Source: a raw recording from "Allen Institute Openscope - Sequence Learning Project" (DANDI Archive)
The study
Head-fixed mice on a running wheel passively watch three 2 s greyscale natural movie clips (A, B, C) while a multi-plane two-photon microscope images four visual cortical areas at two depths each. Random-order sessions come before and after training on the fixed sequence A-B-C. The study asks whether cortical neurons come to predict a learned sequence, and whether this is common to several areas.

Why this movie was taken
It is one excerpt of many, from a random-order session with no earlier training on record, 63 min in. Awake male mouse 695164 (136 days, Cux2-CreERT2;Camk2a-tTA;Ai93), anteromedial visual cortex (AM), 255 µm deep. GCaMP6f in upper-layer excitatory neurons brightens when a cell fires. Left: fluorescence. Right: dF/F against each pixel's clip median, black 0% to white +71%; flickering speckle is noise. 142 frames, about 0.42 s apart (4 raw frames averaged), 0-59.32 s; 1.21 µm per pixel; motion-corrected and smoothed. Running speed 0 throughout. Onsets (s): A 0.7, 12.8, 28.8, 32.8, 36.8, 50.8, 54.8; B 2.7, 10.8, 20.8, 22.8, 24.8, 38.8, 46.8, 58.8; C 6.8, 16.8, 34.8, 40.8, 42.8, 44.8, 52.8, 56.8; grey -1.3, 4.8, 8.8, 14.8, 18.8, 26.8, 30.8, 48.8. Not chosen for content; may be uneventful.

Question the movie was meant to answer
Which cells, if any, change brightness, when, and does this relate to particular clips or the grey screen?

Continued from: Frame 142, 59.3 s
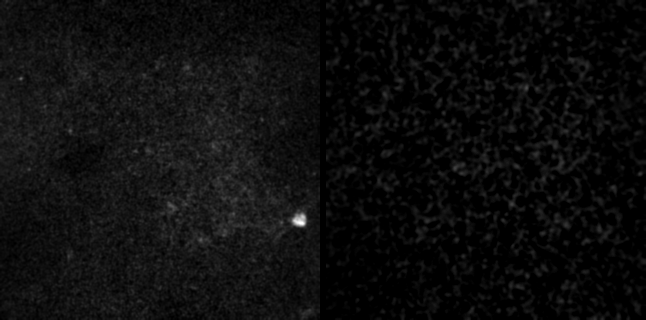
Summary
Upper-layer excitatory neurons in AM turn spikes into calcium entry, which GCaMP6f reports after a short delay; pumps, exchangers and buffers then end the signal. In this stationary mouse the population fired sparsely. Activity passed between cells: an upper neuron at 0.0 s that fired again at 29.0 and 31.6-32.8 s, a far-side neuron at 1.7 s, another upper neuron at 2.5 s, mid-field, lower-left and corner cells together at 7.2 s, two neurons at 9.7 s, a neighbour of the lower-centre cell at 15.6-17.2 s, the lower-left and corner cells again at 29.9 s, and a different upper neuron at 58.5 s. Most returned to baseline within about 1-2 s.

The exception was the bright edge neuron. From about 20.6 s it fired repeatedly, and calcium rose in its soma and much of its visible dendritic tree (21.0, 22.3, 23.1, 26.1-26.5, 27.3 s), probably through back-propagating spikes. The dendrites emptied between bursts, often halving in 0.1-0.3 s, while the soma stayed loaded. It partly cleared before 26.1 s, then stayed off scale until about 30.3 s and reached baseline by about 34.1 s. Only weak or brief events followed.

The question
Partly answered. The movie shows which cells brighten and when, but establishes no reliable link to a clip or to grey. The best candidate is the far-side neuron, which fired clearly only 1.0-1.4 s into A (1.7-2.1 and 34.1 s) and left a trace at that phase at 56.0 s. It was silent in four of seven A clips, and with about twenty cells compared this could be chance. The edge neuron's episode overlapped three B presentations (20.8, 22.8, 24.8 s). However, it may have begun at 20.2-20.6 s, before B, showed no clear rise just after the 24.8 s onset, and left no tail around the B clips at 38.8 and 46.8 s. The lower-centre cell rose in A, grey and C, and perhaps B. Mid-field, lower-left and corner cells rose together 0.4 s into C at 7.2 s but did not repeat this in later C clips, and the lower-left and corner pair also fired in A. Different cells fired in C at 53.4, 54.7 and 58.5 s. With 7-8 presentations per condition, weak or unreliable responses remain possible.

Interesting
1. The edge neuron combined high resting fluorescence, repeated bursting and slow unloading of its soma. It may overexpress GCaMP, buffer calcium heavily or be unusually excitable. Epileptiform events were reported in 1 of 7 mice of this Cux2;Camk2a-tTA;Ai93 genotype [PMC5604087], but there they were detected as population signals, whereas this involved mainly one cell. The episode is clear; its cause is not. Targeted electrical recording with imaging, and its activity across the whole session, would test this.

2. Its tree lit up at 26.5 s, nearly vanished at 26.9 s, returned at 27.3 s and was almost dark at 28.2 s beside an off-scale soma. Separate bursts with fast dendritic clearance explain this best: branches faded within the range of decay of other neurons in the field, never fell below their resting visibility, and resting cells kept their contrast. A small depth contribution cannot be excluded. Why the soma alone stays loaded for seconds is open; faster imaging with a calcium-independent fluorophore would help.

3. A bright patch, a beaded process and a lower-border spot were active together at 2.9-5.0 s, with the edge soma near baseline, and again from about 26 to 29 s. They probably belong to one or more other neurons, and both episodes overlapped a B clip, though other B clips lacked them. Whether they are one cell is unknown; a depth stack or single-cell labelling would show whose they are.

